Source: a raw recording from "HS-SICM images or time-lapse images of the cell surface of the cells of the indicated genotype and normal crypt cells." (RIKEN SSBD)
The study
The authors use high-speed scanning ion conductance microscopy, in which a glass nanopipette maps surface height point by point without contact or labels, on live organoid-derived cells from normal mouse intestinal crypts, mouse intestinal tumours with different driver mutations, and human colon cancers.

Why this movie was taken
It is one of a set with one recording per condition, apparently so that cell surfaces can be compared between genotypes and with normal crypt cells. These cells are AKTPF: ApcΔ716, KrasG12D, Tgfbr2-/-, Trp53R270H, Fbxw7-/-. No stimulus is recorded. The view is top-down on the surface (apical, inferred). Colour is relative height, dark brown low through gold to white high (usual convention; no colour bar). There are 22 frames, listed as 26.0 s apart, 0 to 546 s, with no printed clock. The lateral and height scales are unknown; the field is probably some micrometres wide. Images are 400 x 400 px, probably interpolated from 50 x 50 scan points. Each frame appears levelled, so overall rise or fall is not shown. Frames are not aligned, so a shift of the whole pattern may be cell movement or drift. Straight vertical streaks or steps and single-point specks are probably scan artefacts.
Question the movie was meant to answer (inferred): what is the surface relief of AKTPF cells, and does it change over about 9 min?

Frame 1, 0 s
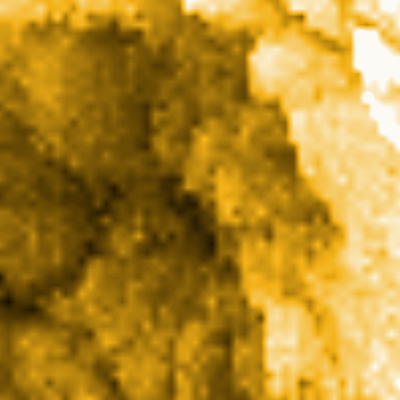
The surface of living AKTPF tumour cells is a plasma membrane held up by a thin actin cortex, and its relief reflects the balance between actin polymerisation pushing outward, myosin tension and membrane-cortex attachment. In normal intestinal epithelium, bundled actin supports microvilli on the apical face. These cells combine Wnt activation through Apc loss, active Kras, lost TGF-β receptor signalling, mutant p53, and loss of Fbxw7, which normally targets proteins such as Myc, cyclin E and Notch for degradation. In other cells, active Ras can drive Rac-dependent ruffling, so a folded, restless surface is plausible here, but one genotype alone cannot assign it to a mutation. The repeated height maps will test whether the relief holds or remodels over nine minutes without a stimulus.

At the start, the surface is strongly uneven. A tall, broad plateau drops abruptly along a scalloped edge to an intermediate shelf, then to a lower region where low mounds are separated by branching grooves. The terraces probably represent membrane folds or ruffles, although the tall part could be a neighbouring cell or a cell margin. No regular microvillar array is resolved, but the coarse sampling could miss one. A single map cannot show whether any edge is moving.

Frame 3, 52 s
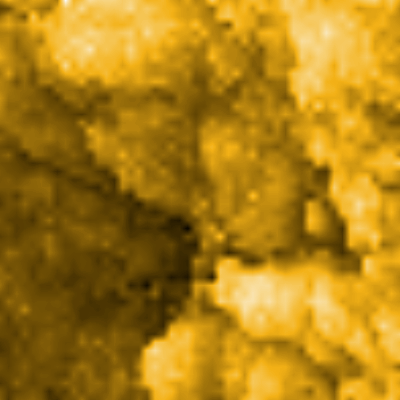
The AKTPF cells are remodelling their surface within tens of seconds, without a recorded stimulus. By 26 s the tall plateau has lost its continuous cliff, leaving a raised corner and separate patches. By 52 s a high, lobed fold stands beside the persistent low basin, another rounded rise occupies the formerly low upper-left surface, and the low mounds at lower left have given way to deeper ground. Drift may carry some of the relief sideways, and levelling can exaggerate opposite height changes, but a rigid shift alone would not produce these new boundaries.

This speed fits membrane folds pushed up by branched actin and subsiding as the actin disassembles or myosin pulls it back, so ruffling is probable. Blebs, driven by pressure where membrane detaches from cortex, can also grow this fast. The plateau's break-up makes a stationary neighbouring cell less likely, although a moving cell margin remains possible.

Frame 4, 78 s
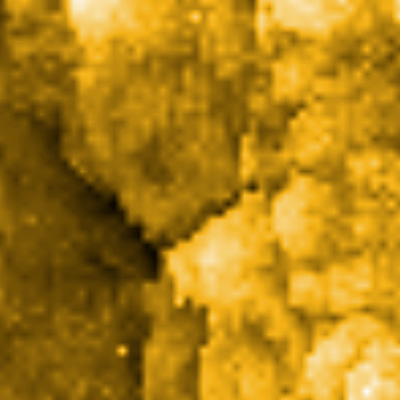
The tall fold moves over the neighbouring shelf while other parts of the surface sink, so the relief is redistributed within one scan interval. The fold's blunt, roughly level margin has become a wedge with a long oblique edge; its tip has moved toward the low basin, and ground that was intermediate shelf at 52 s is now high. The lobe beside the basin has subsided to shelf height, the rise at upper left now shows only against the top of the field, and a rounded rise stands at lower right.

The fold as a body lies farther left and up, and the basin corner also shifts left by less than a tenth of the field, so drift or movement of the whole cell probably contributes. An upward shift could also carry the upper-left rise partly out of view and bring the lower-right one in, so neither need have shrunk or formed here. Yet the fold's upper edge turns and the shelf margin moves down toward the basin, opposite to the fold, which a rigid shift cannot do. A steep, fairly straight edge fits an actin-driven sheet or ruffle better than a round bleb, though a neighbouring cell's margin sliding over the shelf remains possible. The basin itself persists, suggesting a quieter cortex there.

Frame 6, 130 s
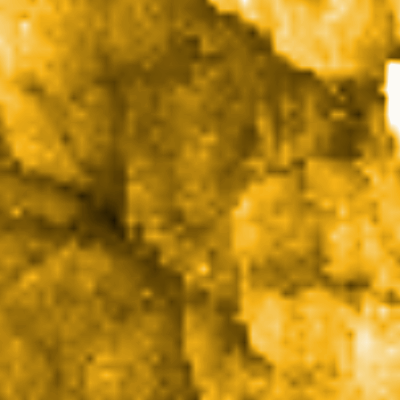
The tall fold spreads and then collapses within about 50 s, so the cells are cycling these protrusions rather than extending one steadily. By 104 s its wedge-shaped tip has broadened into a blunt, steep front along the basin. By 130 s the high ground ends well behind that front, in rounded lobes, while an intermediate step remains near the old margin. Much of the fold therefore probably sank in place, as a ruffle would when its actin disassembles or myosin compresses it, though backward retraction may contribute.

Meanwhile another tall surface with an oblique edge has extended over the upper-right shelf, so protrusion has shifted to a new site, or a neighbouring cell's margin has moved in. The basin has narrowed to a groove as the floor below it rises relative to its surroundings, which weakens my suggestion of a quieter cortex there, although levelling could contribute. The abrupt, saturated block at the right border may be a scan error.

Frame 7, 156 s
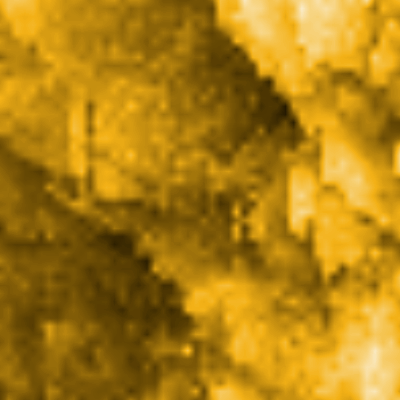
The AKTPF cells are extending the second tall fold along its oblique margin while the older folds beside it break down. The margin hardly moves at the top of the field but swings down across the low shelf, so high membrane now reaches toward the older folds at right. Their upper lobe has largely sunk to shelf level, while the lower one again meets the basin boundary as raised ground. This uneven advance and collapse fits local actin assembly and disassembly better than rigid drift, though a neighbouring cell sliding in could also give the long edge. Some straight-sided blocks within the folds are probably scan errors.

The boundary with the lower-left floor stays nearly in place, but the floor now sits much lower relative to the shelf, turning the groove into a single step. The floor's rise at 130 s was therefore short-lived or partly produced by levelling. The lasting boundary may be a cell margin or a stable cortical fold; height alone cannot distinguish them.

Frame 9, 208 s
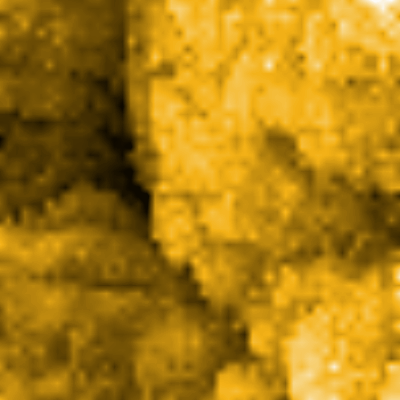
The AKTPF cells lose the height difference between shelf and folds while much of the terraced pattern appears to move, so remodelling and displacement are mixed here. By 182 s the second tall fold has shrunk toward the upper-right corner, leaving an oblique groove along much of its old edge. By 208 s the former shelf forms one broad plateau with the remaining folds, cut only by a short groove.

The margin beside the low floor swings upright and ends as a nearly continuous cliff, about a fifth of the field farther right at its middle, and the former upper-left shelf becomes the deepest ground. The margin's lower corner and the groove also lie farther right and down, so drift or movement of the whole cell could produce much of this apparent retreat. Local withdrawal by myosin contraction or actin loss may add to it, but the maps cannot separate the two. My reading of a fixed cortical fold now looks less likely; a mobile cell or lamellar margin fits better. Levelling may exaggerate the cliff's height, and its straight upper part may include scan error.

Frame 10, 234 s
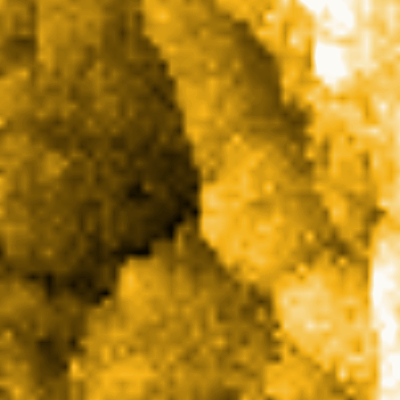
The AKTPF cells raise a tall fold behind the shelf margin again while the margin itself lies farther back, so the broad plateau at 208 s was only a brief state. The margin's middle moves about a tenth of the field and its upper end much less, turning the upright cliff oblique and widening the deep ground beside it. Behind it, a long groove splits the plateau, leaving a narrow shelf below the renewed high surface at upper right. The lower floor also remodels: its broad boundary gives way to a raised wedge with a steep margin that meets the shelf.

The floor's junction with the shelf moves the same way as the margin by a similar amount, so drift or movement of the whole cell probably carries part of this retreat. It does not account for all of it, because the upper end lags and the groove and wedge are newly distinct. Local actin loss or myosin contraction may therefore withdraw the margin further while actin assembly lifts the fold nearby. The stepped, steep-edged sheets fit overlapping ruffles or lamellae better than round blebs, though overlapping neighbouring cells remain possible. Levelling may deepen the low ground, and the straight-edged strip at the right border may be partly scan error.

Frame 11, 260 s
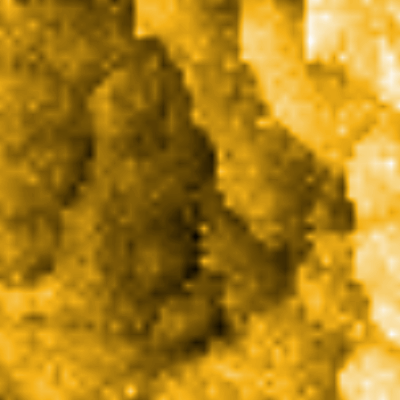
The AKTPF cells no longer hold the raised wedge where it stood on the lower floor, but this need not mean that it collapsed. Low ground with small leftover patches now crosses the wedge's former area, while raised surface with a similarly oblique upper edge lies lower down and to the right. The shelf's margin also appears lower and to the right, by roughly a fifth of the field, so drift or movement of the whole cell could have carried the wedge down. Sinking of a transient actin ruffle remains an alternative, and the maps cannot choose between them.

Other changes are harder to assign to a shift. The shelf narrows to a tapered tip, an uneven change that fits local myosin contraction or actin loss. Behind it, a tall fold overhangs the upper groove, and high lobes now line the right side; some of this may have entered from above the view. The deep ground fills in relative to its surroundings and gains a low, curved step, probably a new fold, although levelling could account for part of the rise. Straight vertical edges at the top are probably scan errors.

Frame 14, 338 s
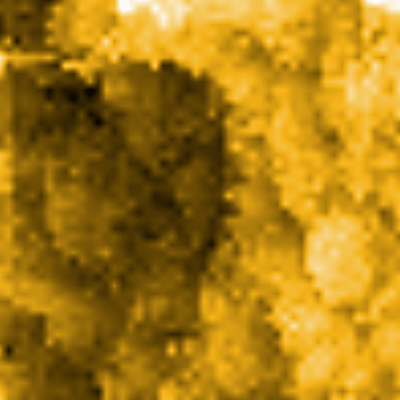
The AKTPF cells switch from withdrawing the shelf margin to extending raised surface around the deep ground, which becomes a rounded basin. By 286 s the lower margin has pulled back further, but by 312 s raised surface covers that notch again and a high sheet spans the top. By 338 s the sheet has pushed farther down over the basin, while the margin at lower right has advanced toward it. The lobe on the right shifts up and left as the upper edge moves down, so drift cannot account for all of this.

Renewed branched-actin assembly probably drives the advance after local contraction or actin loss. The long, smooth-edged folds behind it have merged into rougher high ground with one distinct rounded lobe, which could be a ruffle remnant or a bleb. The partial enclosure resembles a circular ruffle, but no continuous rim or closure is visible, and neighbouring cell margins remain possible. The toothed edge and the streak at upper left are probably scan errors.

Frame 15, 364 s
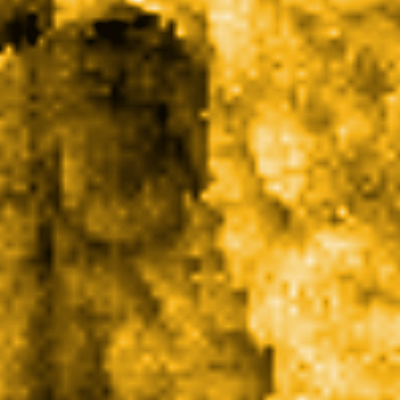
The AKTPF cells raise the surface to the right of the basin into a broad high plateau, while the sheet that had advanced over the basin's top no longer covers it. The basin's upper edge, its lower right corner and probably the neighbouring lobe all shift upward, and the basin's right margin and the high ground below it shift slightly left, so drift or whole-cell movement likely explains much of this interval. The sheet's retreat therefore cannot be read simply as retraction, and some of its earlier advance may also have been displacement.

The shift is not rigid, however: the lobe travels roughly a quarter of the field, if it is the same lobe, but the right margin less than a tenth. The right margin also straightens, and below it the intermediate shelf is largely replaced by high ground ending in a steep, stepped front above a lower rounded terrace. Local actin assembly probably lifts this surface, although an overlapping neighbouring cell or levelling could contribute. The basin stays open at its lower left, so a closing circular ruffle now looks less likely.

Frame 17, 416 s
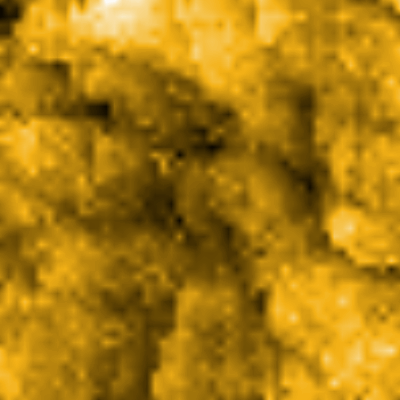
The AKTPF cells first divide the broad plateau into separate sheets, and then the two sides of the surface trade height while much of the finer relief stays in place. By 390 s grooves divide the plateau into overlapping, stepped folds, and low ground extends below the basin toward the bottom of the field. By 416 s high surface spans the top, the left side has risen to shelf height, the right side has sunk, and the basin survives only as an irregular low band.

A simple change of tilt accounts for about two-fifths of the height change from 390 to 416 s, more than in any other interval so far. Levelling, or tipping of the cell, could therefore produce much of the left side's rise and the right side's fall. The lower edge of the right-hand lobe and the steps below it stay nearly in place, so lateral drift explains little. What tilt does not explain is local: surface fills much of the basin, and the lobe's upper part sinks, probably as actin assembles in one place and is lost or compressed by myosin in another. The lobe's surviving end looks bleb-like, but it is what remains of a longer fold, which favours a ruffle remnant.

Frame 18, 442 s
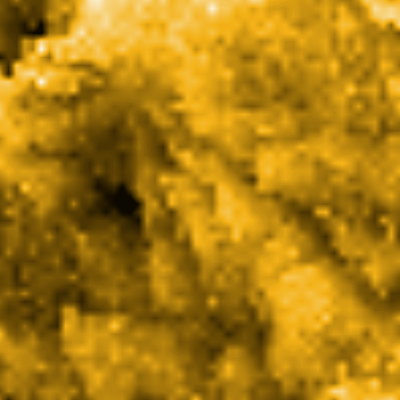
The AKTPF cells replace the central low band with a raised oblique ridge, while low ground concentrates in a pit to its left. The ridge runs down to the lower-right mound, whose left margin stays nearly in place, so whole-field drift explains little of this change. Actin assembly probably lifts the membrane locally as support is lost nearby. The ridge's narrow, parallel crests look more like small ruffles than one rounded bleb, although coarse sampling and blocky scan errors could break up a smoother fold.

On the right, raised surface fills the upper part of the upright groove, leaving an oblique groove below it, and the distinct lobe is no longer recognisable. It has probably flattened or merged with neighbouring surface. The middle left is again lower than its surroundings, so its rise at 416 s was brief or partly a levelling effect. The pit may be a gap between folds; one map cannot show membrane uptake there.

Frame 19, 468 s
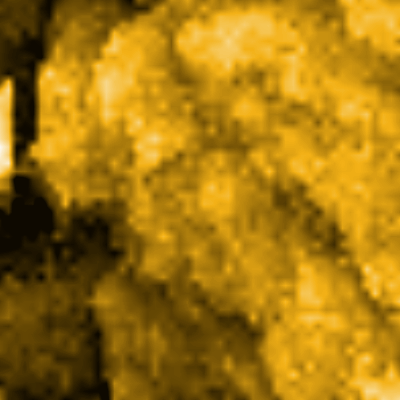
The AKTPF cells cover the central pit with a broad, raised sheet, while low ground opens along the sheet's left and lower-left margins. The pit therefore lasted about one scan interval, which favours a temporary gap between folds over a stable invagination. The oblique groove on the right and the left margin of the lower-right mound stay nearly in place, so whole-field drift explains little of this change.

Branched-actin assembly probably lifts and spreads the sheet, whose overlapping, stepped lobes look more like lamellae or ruffles than one round bleb. The ridge's narrow crests have merged into this surface, so they were either short-lived ruffles or a smoother fold broken up by scan errors. At lower left, the surface sinks relative to the sheet, perhaps through actin loss or myosin contraction, though levelling could exaggerate the contrast. A neighbouring cell sliding over the pit remains possible. The straight-edged strip and slot at far left are probably partly scan error.

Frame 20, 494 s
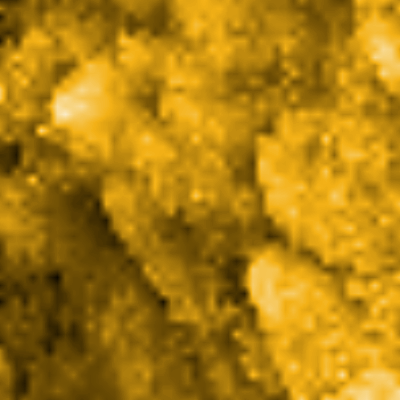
The AKTPF cells break the broad central sheet into separate terraces within one scan interval, so it was as short-lived as the earlier folds. Its lower middle sinks into a low band beside the lower-right mound, leaving a narrow intermediate shelf with a long oblique edge, while its upper left rises into a smooth, tall wedge. On the right, raised surface covers the oblique groove that had held its place, forming a tall plateau with a steep left margin and a new groove between it and the mound. The high lobe at the top largely subsides.

The mound's upper end extends or shifts left toward the new low band, while its lower margin moves slightly right, so rigid drift cannot explain both. Local loss of actin support or myosin contraction probably lowers the centre, while new assembly lifts the wedge and the plateau. The layered, straight-edged steps again favour lamellae or ruffles, though overlapping cells remain possible and the wedge alone could be a bleb.

The deep ground at left largely fills in, partly perhaps through levelling. The tall strip and slot there are gone, which supports reading them as scan errors.

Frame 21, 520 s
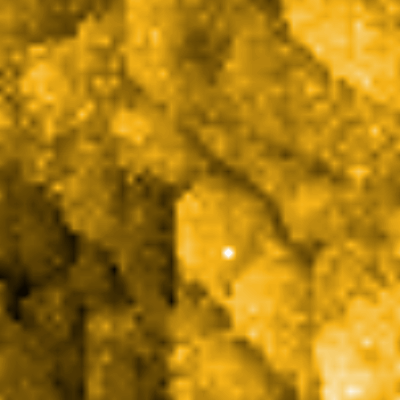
The AKTPF surface relief travels mostly as a connected pattern, so this interval shows displacement more than new fold assembly. The lower-right mound, the groove behind it and the long shelf margin all shift up and left by a similar amount, roughly a fifth of the field. The high block now at the centre is therefore probably the same mound carried in, not a fresh protrusion. Drift or movement of the whole cell could do this, and the maps cannot separate them. The larger sheet at upper right and the rounded mound at the bottom may likewise have entered from outside the view.

Beyond the shift, the terrace behind the groove sinks relative to the mound, perhaps through actin disassembly or contraction, although levelling could contribute. The upright cliff on the mound may be partly scan error. The tall wedge may have left the field, so its loss is not evidence of collapse. Such a large shift also means my earlier notes may overstate how quickly some folds formed and disappeared.

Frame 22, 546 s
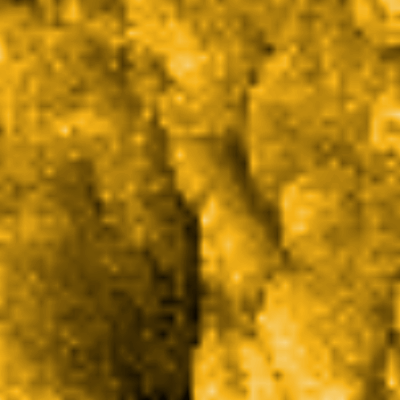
The AKTPF cells narrow the central mound and draw it into a longer oblique ridge, while part of the pattern moves back toward the lower right. The mound's left margin and the notch below it shift right, and the margin slightly down, by less than a tenth of the field, partly reversing the previous displacement. The groove behind stays nearly in place at its lower end and becomes steeper and wider, so the shift is not rigid and the mound really narrows. Myosin contraction or actin loss probably pulls in the margin, while actin assembly lifts surface joining the ridge's upper end.

The upper-right sheet largely subsides or withdraws, and the steps on the low left ground blur into a slope toward a cliff, partly perhaps through levelling. That cliff persists and lengthens, so my suggestion of scan error there looks weaker; a real cell or lamellar margin is likelier.

Over nine minutes the folds and grooves never settle, consistent with ruffling, yet the right side of the field stays higher on average than the left in every map. A lasting cell-scale slope, perhaps the flank of a cell or an overlap between cells, therefore underlies the restless folds. Height alone cannot identify the actin machinery or assign it to a mutation.

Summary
The surface of these AKTPF tumour cells is membrane supported by an actin cortex. Local actin assembly can push it into folds, while disassembly or myosin tension can lower them. Over 546 s, with no recorded stimulus, the right side of the field stayed higher than the left in every map, but the folds on this slope never held one arrangement. The tall plateau at 0 s broke up by 26 s, and another fold spread by 104 s and sank by 130 s. From 182 to 286 s the shelf margin moved about two-fifths of the field away from the low floor; displacement of the whole pattern probably contributed, with uneven local withdrawal. The wedge of 234 s may have been carried down rather than lost by 260 s. By 338 s raised surface partly enclosed a rounded basin. From 390 to 416 s the two sides traded height, largely a change of tilt, as the basin filled irregularly. A pit at 442 s was covered by a broad sheet at 468 s, which split into terraces by 494 s. At 520 s the pattern mostly shifted as a unit, and at 546 s it moved partly back while the central mound narrowed. Ruffles or lamellae are the likeliest structures, but blebs and sliding neighbouring cells remain possible.

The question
The movie answers partly. The relief consists of stepped sheets, oblique ridges and rounded lobes separated by grooves and deep basins, with no regular microvillar array resolved. The normal crypt recording resolves none either in the maps examined, so their absence here is not evidence of loss. The relief does change: a region that was high at 104 s had sunk by 130 s with little net shift, and at 442–468 s the pit filled beside nearly fixed landmarks, so rigid drift is not the whole cause. Rates are less certain. The 520 s shift, and probably 182–260 s and 338–364 s, show that displacement can mimic folding; levelling can mimic rise and fall; and ruffles on living cells can move too fast for slow scans, which distorts them (osteoblasts, PMC7961864).

In the companion recordings, taken at slightly shorter intervals, the displayed relief is about one and a half times as strong here as in AKTP or normal crypt cells, and stronger still than in A or AK cells, provided the height colours are comparable. Relative to its own relief, however, the crypt surface changes about as much from scan to scan. With one recording each, no difference can be assigned to a mutation.

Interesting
1. Several folds lasted only one or two scan intervals, most clearly the fold that sank by 130 s and the central sheet of 468 s. This could mean rapid actin turnover; oncogenic K-Ras activates Rac and promotes ruffling in other cells (PMC4453128). The normal crypt cells' similar relative change argues against turnover alone being a Kras effect. I am moderately confident that folds are short-lived, but not about the cause. Faster, drift-corrected scans with an actin reporter and Arp2/3, Rac or MEK inhibitors would test it.

2. The steep, lasting slope with a lower and a higher side could be the flank of a cell or one cell overlapping another, with folds moving across it. It is present in every AKTPF map but not in every map of the other mouse recordings, which may reflect where the field was placed. Confidence is low. Wider scans with a membrane or junction marker would show whether a cell border runs through the field.

3. The basin at 338 s and pit at 442 s were partly bordered by raised folds and later covered. They could be sites of macropinocytosis, which oncogenic Ras promotes in other cells (PMC4453128), but no closure was seen, so confidence is very low. Dextran uptake imaged during scanning would distinguish uptake from temporary gaps between folds.

